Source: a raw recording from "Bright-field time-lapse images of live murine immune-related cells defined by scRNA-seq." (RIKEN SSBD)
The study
The depositors filmed single live mouse cells in bright field, isolated each with an automated cell picker and profiled it by single-cell RNA sequencing, which gave its type. One set covers three cell lines (T cell, leukemia, hematopoietic progenitor), the other primary blood CD4+ T, CD8+ T and B cells.

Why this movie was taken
It is one of many single-cell recordings pairing label-free images with a sequencing-defined type; it was not chosen for any event. This cell was typed as the leukemia line; the lines were apparently imaged as a mixture (inferred from the file name). Greyscale transmitted light, Nikon Ti2-E, 20x objective, one focal plane, no fluorescent marker; brightness is optical contrast and depends on focus. Single panel, 30 frames, 1 min apart, 0 to 29 min. The field is 32 x 32 µm, enlarged 4x from 100 x 100 px (0.08 µm per pixel as shown), with fixed contrast and no frames dropped or averaged. The crop appears re-centred on the cell in each frame, so travel cannot be read. No treatment or stimulus is recorded; medium, temperature and substrate are unknown.

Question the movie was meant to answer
No specific question is stated; what do this cell's outline, surface and internal texture look like over 29 min, and does anything change?

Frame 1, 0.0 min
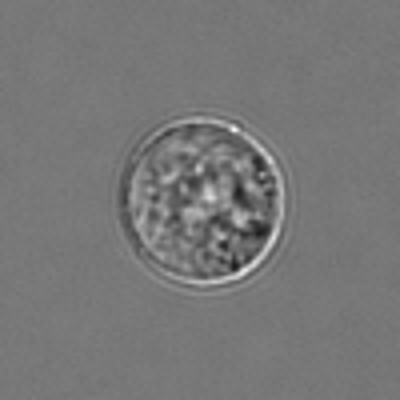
This leukemia cell is resting as an almost perfect sphere about 12-13 µm across, with no lamellipodium, uropod or bleb visible at its edge. In white blood cells generally, a contractile actomyosin cortex under the membrane works against internal pressure. When tension is even and adhesion weak, the cell rounds up, while local actin assembly or cortical weakening would push out a ruffle or bleb. The smooth, unbroken rim fits the rounded state, and the intact edge and richly textured interior suggest a live cell, though one frame cannot prove it.

Contrast comes from refractive-index differences and focus, so organelles cannot be named with confidence. Such blasts typically carry a large nucleus in a thin shell of cytoplasm packed with mitochondria and vesicles. Here no nuclear border or condensed chromosome plate stands out, so rounding for mitosis is neither supported nor excluded. Coarser, higher-contrast granules lie toward one side beneath the cortex, probably an organelle-rich zone beside an off-centre nucleus. A single compact bright point on the rim may be a small surface fold or vesicle.

With no stimulus recorded, the next 29 min test whether this cell holds its shape or spontaneously ruffles, blebs or divides, and how fast its contents rearrange.

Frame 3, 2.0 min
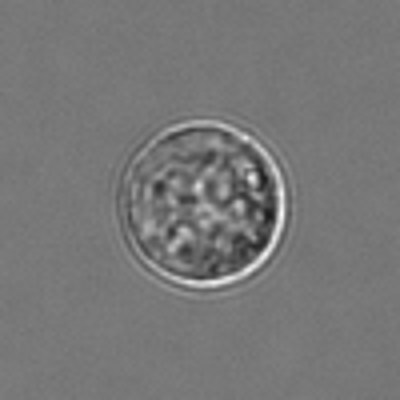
The leukemia cell keeps its resting sphere while its contents rearrange. The outline stays round and about 12-13 µm across with no bleb or ruffle, so the cortex is probably holding even tension. Inside, most of the fine texture is different after each minute. In living white cells, organelles are moved by motors on microtubules and jostled by actomyosin fluctuations as well as by thermal motion, which could reshuffle them this fast. A small focus change or roll would also alter the pattern, and the rim has broadened slightly, so not all of this change can be credited to transport.

Coarse granules are still seen beneath the same side of the cortex, but that is also the side where the cell looks darker and its rim brighter, as uneven illumination would make it. The contents may therefore be polarised, but the evidence is weak. The compact point on the rim also persists, shifting by roughly 1 µm in the second minute; it is probably a real surface feature carried by cortical drift or slight rotation.

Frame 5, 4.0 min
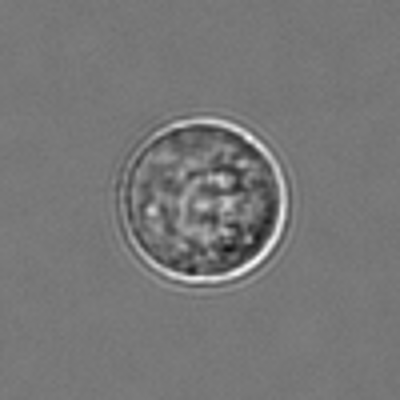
The leukemia cell goes on remodelling its interior inside a steady cortex. Its outline is still a bleb-free sphere about 12-13 µm across, so the cortex has neither yielded nor started a protrusion. The bright granules beneath one side of the cortex can still be picked out at 3 min but are gone from that spot at 4 min, when a bright cluster lies roughly 2 µm further in. The same granules may have been carried inward by motors along microtubules, but a minute between frames is too long to trace them, and they could equally have left the focal plane or turned with the cell.

A curved band now arcs around the middle of the cell. It could be a fold of the nuclear envelope or aligned organelles, but it appears in this frame only. With the granules displaced and only the shading left on that side, a lasting polarity remains unproven. The rim point persists, creeping less than 0.5 µm further along the edge in the same direction as before, which favours a real surface feature.

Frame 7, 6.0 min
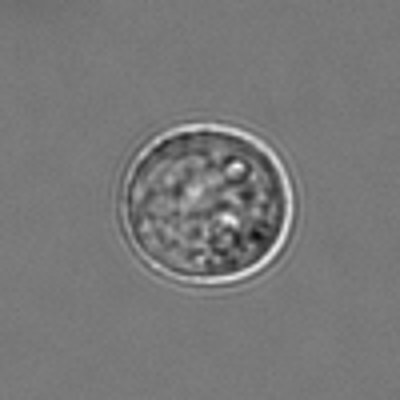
The leukemia cell's cortex has begun to deform gently, the first departure from a sphere. At 5 min its edge is slightly flattened along one side, leaving a blunt corner, and by 6 min that corner has smoothed into a clear oval, about 13.2 by 12.3 µm. Small imbalances in actomyosin tension could do this without detaching membrane or driving a protrusion; a slightly non-spherical cell turning in place is an alternative. No bleb or ruffle forms.

Inside, a rounded body about 1.5-2 µm across with a sharp border is visible at 5 and 6 min, shifting by about 1 µm, so it outlasts the fine texture. It is probably a large vesicle or lipid droplet, but bright field cannot tell which. A second bright body appears deeper in the cell at 6 min only, by transport or by entering focus. The curved band is gone, giving no support for a stable nuclear fold. The rim point slides a further 1.2 µm or so along the edge by 5 min, the same way as before, then is lost at 6 min, so it may have flattened, or rotated out of view.

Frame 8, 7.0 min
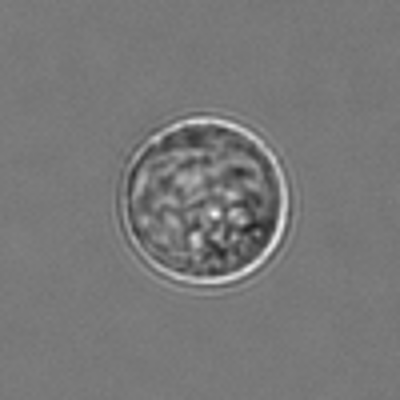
The leukemia cell's cortex has recovered its round outline: the oval of 6 min is gone and both axes are again about 13 µm. Deformation and recovery within a couple of minutes suit a brief tension imbalance that evened out, although a slightly oval cell turning in place would look the same. No bleb or ruffle has followed, so the flattening was not the start of a protrusion.

The sharply bordered body seen at 5 and 6 min is no longer in its place, through transport or defocus. A bright rounded body deeper among the granules lies only about 1 µm from the second bright body of 6 min and probably continues it. The contents as a whole keep much of their layout from 6 min with hardly any turn, which makes a large roll in this minute unlikely. Coarse granules are again crowded into one half of the cell, while smoother, curved streaks fill much of the other. This modestly revives the idea of an organelle-rich zone beside an off-centre nucleus, though no continuous nuclear border is visible.

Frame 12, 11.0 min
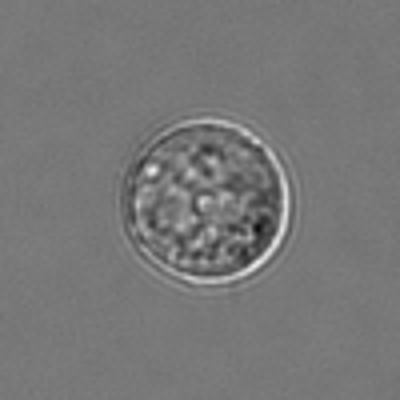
The leukemia cell's contents lose their two-sided arrangement while its cortex keeps flexing slightly. At 8 min coarse granules still crowd one half of the cell, but by 9 min the texture is nearly even, and at 10-11 min bright bodies lie through the middle and opposite side. A roll that brings the granule-rich side toward the viewer could do this within a minute, as could a focus shift. Motor-driven dispersal is possible, but no granule can be traced outward. The darker zone by the original side persists, probably partly as uneven illumination, so it is weak evidence of polarity.

A rounded body about 1.3 µm across stays near the centre at 10 and 11 min, probably a vesicle or lipid droplet, while a bright granule beneath the opposite cortex appears only at 11 min.

The edge is faintly angular at 8 min, flattened along one side at 10 min and round at 11 min. The recovery at 7 min was therefore one swing of a recurring submicron fluctuation, from varying cortical tension or turning. No bleb or furrow forms.

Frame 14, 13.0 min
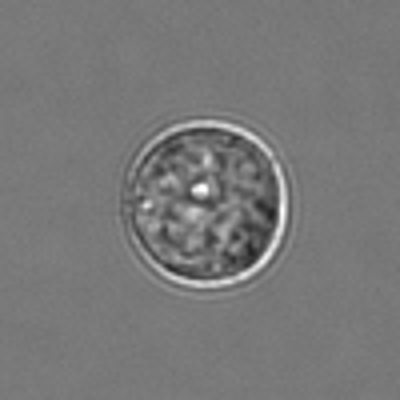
The leukemia cell keeps shuffling its contents, and its larger bodies probably outlast the fine texture. A rounded body near the centre can be matched through all three frames, shifting roughly 1 µm per minute. This is compatible with motor transport or jostling by the cytoskeleton. It brightens sharply at 13 min, but the rim also broadens, so a focus change may make a vesicle or lipid droplet act as a stronger lens; new content need not have accumulated.

Beneath the cortex, the granule of 11 min may be the one about 2.7 µm further along the edge at 12 min, which then stays near that spot. A small kink in the rim meanwhile shifts the opposite way around the cell. If both matches are right, simple in-plane rotation cannot explain them, though a roll could. Another bright granule appears near the cortex at 12 min only.

The outline is slightly angular at 12 min and round at 13, continuing the earlier fluctuation without a bleb or furrow.

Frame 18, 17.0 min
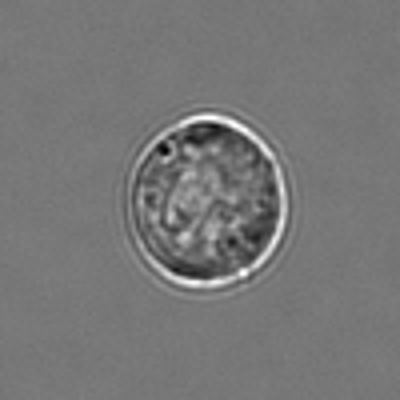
The leukemia cell's cortex deforms locally into a dome. One stretch of the edge is flattened at 14 min, and the outline is nearly round again at 15-16 min. By 17 min that region swells into a broad dome beside a flattened shoulder, leaving axes of about 13.3 and 12.3 µm. The overall elongation only matches that of the smooth oval at 6 min; what is new is the corner. Uneven cortical contraction, pushing contents toward a softer patch, probably explains this; early actin protrusion or a turning non-spherical cell could too. No detached-membrane bleb is evident, and a single frame cannot show whether the dome will last.

Inside, the bright central body probably moves about 3 µm toward the cortex by 14 min, then about 1 µm per minute to a dark, ringed spot beneath the membrane. Motor transport or rolling could carry it; defocus could reverse its contrast. In the last minute the rest of the contents also turn together by roughly 10° in the plane.

Curved dark lines bound a smoother central area at 17 min, suggesting an indented nucleus and weakly favouring interphase. A bright rim point appears far around the edge from the early one, so it is probably a different feature.

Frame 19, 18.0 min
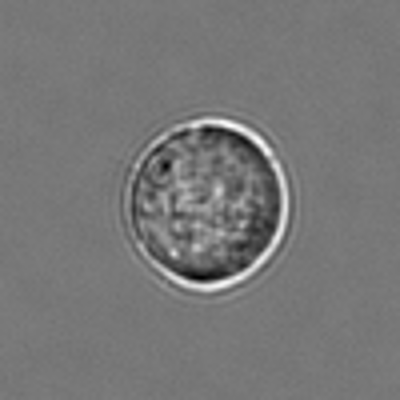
The leukemia cell's cortex smooths out the local dome of 17 min but does not yet return to a sphere. The flattened shoulder fills into an even curve, and the cell rounds part of the way, to about 13.2 by 12.6 µm, nearly halving the difference between its axes. Tension probably evened out around that patch, so the dome was not the start of a lasting protrusion. The remaining oval shape could reflect uneven tension or the angle at which a non-spherical cell is seen. No bleb or furrow forms.

The dark, ringed body, probably a vesicle or lipid droplet, is now about 1 µm further in, so it was not fixed to the membrane. Its ring is wider and fainter, suggesting a change in depth as well as position. The contents turn together by a further 5° or so in the same sense as in the previous minute, while a small notch in the rim stays where it was; the interior may be slipping beneath the cortex. The curved lines and smoother centre give way to granules, which weakens the case for an indented nucleus, and the bright rim point is gone. A slight roll or a focus shift could have removed both.

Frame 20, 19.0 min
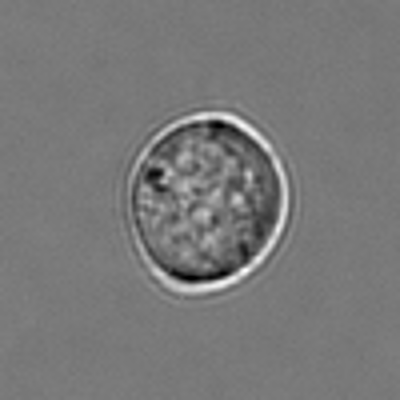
The leukemia cell's cortex deforms again, and more strongly: the cell lengthens to about 14 µm while staying near 12.4 µm across. Its sides flatten near both ends of the long axis, leaving a blunt corner at each end. The evening-out at 18 min was therefore only a pause. Uneven actomyosin tension, squeezing the flanks while softer ends yield, probably explains this. A turning, non-spherical cell could contribute, but the new corners and straight edges suggest real reshaping. The rim remains continuous, without a bleb, ruffle or furrow, so neither migration nor division is evident.

The dark body, probably the same vesicle or lipid droplet, slides a little over 1 µm, mostly along the cortex and only slightly toward it. This is in the sense in which the contents have been turning, though further than the few degrees the rest of them turn in this minute. The body is larger, has lost its ring and has a second dark spot beside it; a neighbour may have come into focus, but fusion or splitting cannot be judged. Single granules still cannot be followed with confidence, so transport, cortical squeezing and rolling all remain possible.

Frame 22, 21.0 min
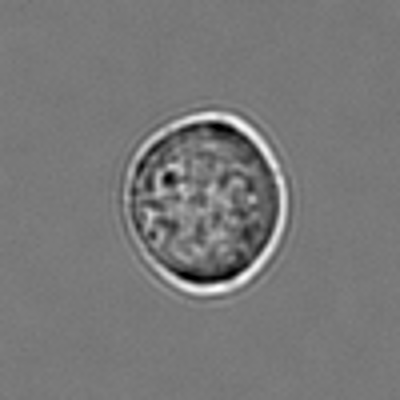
The leukemia cell holds its elongated shape instead of springing back, so its cortex has now been out of round for about five minutes, compared with the 1-2 min swings seen earlier. It stays about 14 µm long and 12.5 µm wide. One blunt end shifts roughly 1.5 µm along the edge by 20 min while the other barely moves, leaving a nearly symmetric oval. Unequal movement of the two ends is poorly explained by rigid in-plane rotation and favours reshaping, probably a longer-lived tension imbalance; a roll could still contribute. The flanks stay convex, so nothing suggests a division furrow, and no bleb or ruffle forms.

Inside, the contents keep turning together in the same sense, by roughly 10° and then 4°, which brings the total since 16 min to about 30°. From 17 to 20 min the small notch in the rim does not turn with them, so the interior may be circulating beneath the cortex. The dark spots under the cortex stand about 1.5 µm apart at 20 min, favouring two neighbouring bodies. At 21 min the inner spot is compact and ringed while the outer has faded, so "the same vesicle" cannot be followed securely. Another small ringed spot and curved folds appear nearby, by transport or a depth change.

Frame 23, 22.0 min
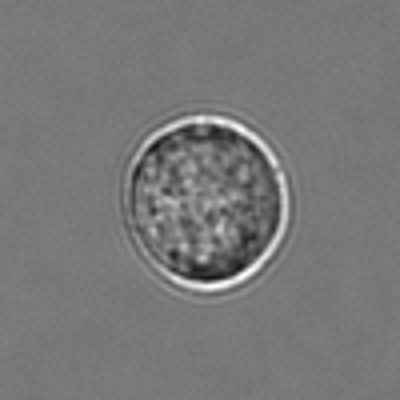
The leukemia cell's cortex begins to relax: the long axis shortens by about 0.5 µm, to roughly 13.4 µm, while the width stays near 12.6 µm. The straight flanks and blunt ends round into a smooth oval, so the stretched shape was probably a temporary tension imbalance and not the start of migration or division. The width does not grow to compensate, so the cell may have thickened along the unseen depth axis or tilted slightly. No bleb or furrow forms.

The small rim notch, about 1 µm further along the edge until 20 min and faint at 21 min, is now clear in almost the same place, which argues against in-plane rotation in this minute. Yet the ringed bodies and curved folds give way to fine, even granules, and the steady turning of the contents can no longer be followed. A roll about an axis near the notch, a focus shift or real reshuffling could do this. A dark spot beneath the cortex lies about 2 µm from the smaller ringed one, but the match is insecure. A bright rim point also appears, at a different place from the earlier ones and again unidentified.

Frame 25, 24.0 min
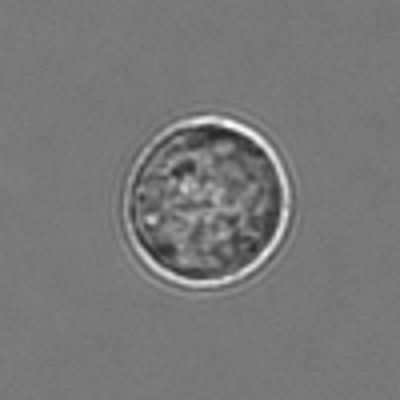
The leukemia cell's cortex finishes relaxing: the long axis shortens slightly to about 13.1 µm against 12.6 µm across, leaving an almost round outline. The elongation was therefore reversible, as expected if uneven actomyosin tension evened out, although tilt could hide some remaining asymmetry. No bleb or furrow forms.

Inside, the even grain of 22 min gives way by 23 min to larger bodies and linear folds, probably through a roll or focus change, since new structures are unlikely to assemble so fast. A dark, closely paired body, perhaps two vesicles or lipid droplets, then persists to 24 min. That pair, a pale oval body near the cortex and a dark patch on the far side all shift about 1-1.3 µm in the same rotational sense, and the contents as a whole turn together by some 10-12°, opposite to their turn between 16 and 21 min. The interior can thus turn either way. A bright granule beneath the cortex barely moves, so simple rigid rotation is incomplete; internal flow or transport may add to it. The linear folds could belong to the nucleus, but they do not form a closed border.

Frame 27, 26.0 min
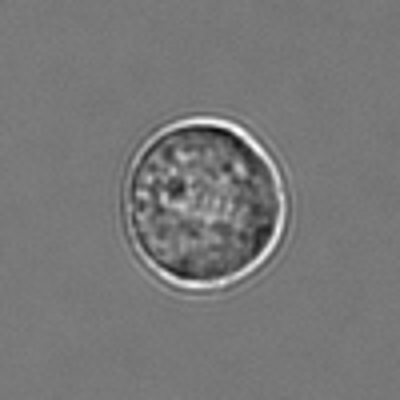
The leukemia cell's cortex deforms again, so the rounding by 24 min was another pause rather than a settled state. The cell narrows slightly at 25 min, and by 26 min one shoulder has flattened over about 4 µm, meeting the neighbouring curve at a blunt corner. The axes are about 13.1 and 12.4 µm. Local actomyosin tightening probably explains this; a turning non-spherical cell could contribute. The flattening is one-sided, with no matching indentation opposite to suggest a furrow, and no bleb forms.

Inside, the dark pair and the bright subcortical granule both shift about 1.2-1.4 µm roughly the same way by 25 min. Parallel motion does not continue the in-plane rotation proposed at 24 min and fits a roll or internal flow better. At 26 min the granule is lost and finer grain returns, through depth change or reshuffling. A dark body may be the former pair, but the match is insecure. Short parallel streaks near the centre appear in this frame only, too little to suggest a spindle.

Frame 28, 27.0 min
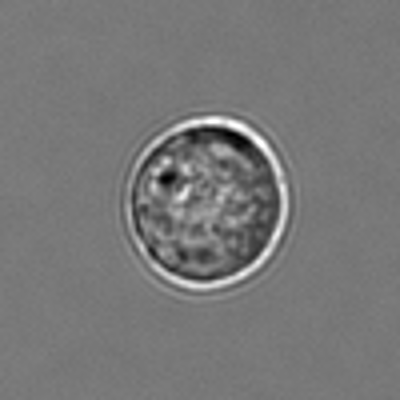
The leukemia cell's cortex releases the flattened shoulder within a minute: the blunt corner fills back into an even curve, while the cell stays slightly oval at about 13.2 by 12.5 µm. Local actomyosin tension probably eased there and internal pressure pushed the edge out again, as in the earlier swings; turning could contribute. The rim stays continuous, with no bleb, ruffle or furrow.

Beneath the recovering shoulder, a dark crescent widens and a pale arc now runs parallel to the cortex. Cytoplasm may have filled the regained space beside an organelle or the nuclear edge, but one frame cannot show this.

The dark body seen at 26 min probably persists, about 1.5 µm closer to the cortex and now much darker and compact (roughly 1.4 by 1 µm), with bright spots around it. The rim is also broader, so a depth or focus change through a vesicle or lipid droplet is likelier than new content. The parallel streaks have gone, which gives a spindle no further support.

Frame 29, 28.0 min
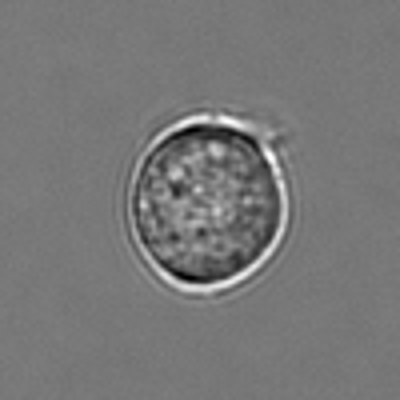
The leukemia cell may be putting out its first small protrusion while its cortex tightens again. At the shoulder that refilled by 27 min, the edge flattens and the bright rim breaks. Faint, irregular material now reaches roughly 2 µm outside it, and a second, narrow gap interrupts the rim about 4 µm further along. The dark inner boundary stays continuous beneath, so the cell body does not look ruptured. A thin actin-driven ruffle would fit this uneven, low-contrast shape better than a smooth, pressure-driven bleb, but a shed vesicle or passing debris is also possible, and one frame cannot decide.

The rest of the cortex reshapes too: the long axis grows to about 13.6 µm against 12.4 µm across, with a blunt corner at the end away from the material and straighter flanks. Uneven actomyosin tension probably drives this, as in earlier swings; no furrow forms.

The compact dark body probably persists about 1 µm further in, but much fainter, and fine grain returns around it. That supports the earlier view that its darkening was a depth or focus effect.

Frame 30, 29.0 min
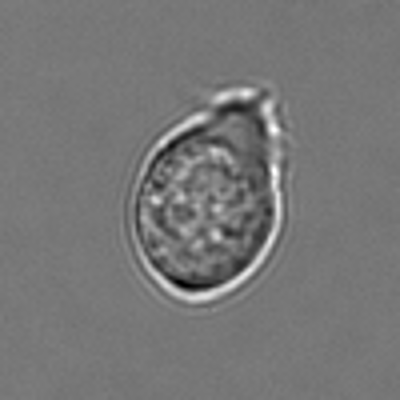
The leukemia cell breaks its symmetry, pushing out a broad protrusion where the faint material appeared at 28 min. Within a minute that shoulder advances about 3 µm on a base about 7 µm wide, turning the cell into a teardrop roughly 16.6 µm long and 11.7 µm across. The body narrows by about 0.7 µm as it lengthens, so squeezing may have helped to push contents forward. The protrusion is continuous with the body, which makes debris or a shed vesicle unlikely.

Its interior is smooth and almost free of granules, with curved dark and bright bands separating it from the granular body. Dense actin excludes organelles, and the beaded, notched edge with faint fringes fits a ruffling pseudopod. A bleb, whose growth is driven by internal pressure and starts without filamentous actin (PMC3989058), would also fill with clear cytoplasm, and the curved boundary could be old cortex left at its base or a nuclear or organelle edge. In other cells the two protrusion types can form together (PMC3989058), so a mixed origin remains possible.

Neither a furrow nor rupture is evident. The cell has probably begun to polarise, but the movie ends before retraction or migration could be tested.

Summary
This leukemia cell behaves as a loosely held sphere: a cortex, presumably contractile actomyosin, balances internal pressure, and small local imbalances change the outline. From 0 to about 4 min the cell stays round at 12-13 µm, with no protrusion. From 5 to 16 min its edge flattens and recovers within 1-2 min, by a micron or less; at 6 min it is briefly an oval of about 13.2 by 12.3 µm. At 17 min it bulges locally, reaches about 14 by 12.5 µm at 19-21 min, then returns almost to round by 24 min. One shoulder flattens at 26 min, refills at 27 min, and shows faint material outside it at 28 min. At 29 min that shoulder advances about 3 µm as a broad, granule-poor protrusion, making a teardrop roughly 16.6 by 11.7 µm.

Inside, the fine texture mostly changes from minute to minute while a few larger bodies can be followed for 2-3 min. The layout is partly kept in place from 6 to 8 min. From 16 to 21 min the contents turn together by about 30° in the plane, and between 23 and 24 min by 10-12° the other way. Motor transport, cytoskeletal jostling, rolling and focus changes probably all contribute to the rest. No division furrow or rupture is seen.

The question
Partly answered. The outline is answered clearly: it is nearly spherical at 0, 7 and 24 min, slightly oval at 6 and 18 min, elongated at 19-21 min and a teardrop at 29 min. The surface is mostly smooth with occasional rim points or notches, and becomes beaded and irregular at 28-29 min. One rim point slides about 2.5 µm along the edge in the first 5 min, and a notch can be seen repeatedly from 12 to 22 min. The interior is granular and keeps changing. A granule-rich side appears at 0-8 min but does not last; the darker shading on that side stays throughout and is probably illumination. The protrusion at 29 min is smooth. What drives these changes is not answered: with one focal plane, no label and 1 min spacing, transport cannot generally be separated from rolling or defocus, and the protrusion appears only at the very end.

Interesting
1. Late symmetry breaking. The cell may be starting to polarise, with a pseudopod, a bleb or a mixture at its front. That it protrudes is very likely; the mechanism is uncertain. Of three other cells of this line in the dataset, two show large, changing protrusions and one stays rounded with shifting blunt corners, so this cell may be passing from one common state to the other. Imaging F-actin and membrane every few seconds, with Arp2/3 or myosin inhibitors, would separate the mechanisms and show whether the protrusion persists or retracts.

2. Larger shape swings precede the protrusion, and the shoulder that flattens and refills at 26-27 min is where it emerges. Rising contractility or a locally weakened cortex could prime that site. Confidence is low, from one cell and one event. Labelled myosin, cortical tension measurements and many cells could test it, with time-lapse controls for light or temperature stress.

3. The contents turn while a rim notch stays put between 17 and 20 min, during the swing into the elongated shape. The turn itself is fairly well supported; whether the interior slips beneath the cortex or the notch is not fixed to it is unknown. Labelled nucleus and cortex, imaged in three dimensions, would tell.

4. The protrusion excludes granules behind a curved boundary. This could be a dense actin network, old cortex at a bleb base or the nuclear edge. The exclusion is fairly clear, though in one frame; its cause is not. Three-dimensional imaging of actin, membrane and DNA would identify the boundary.

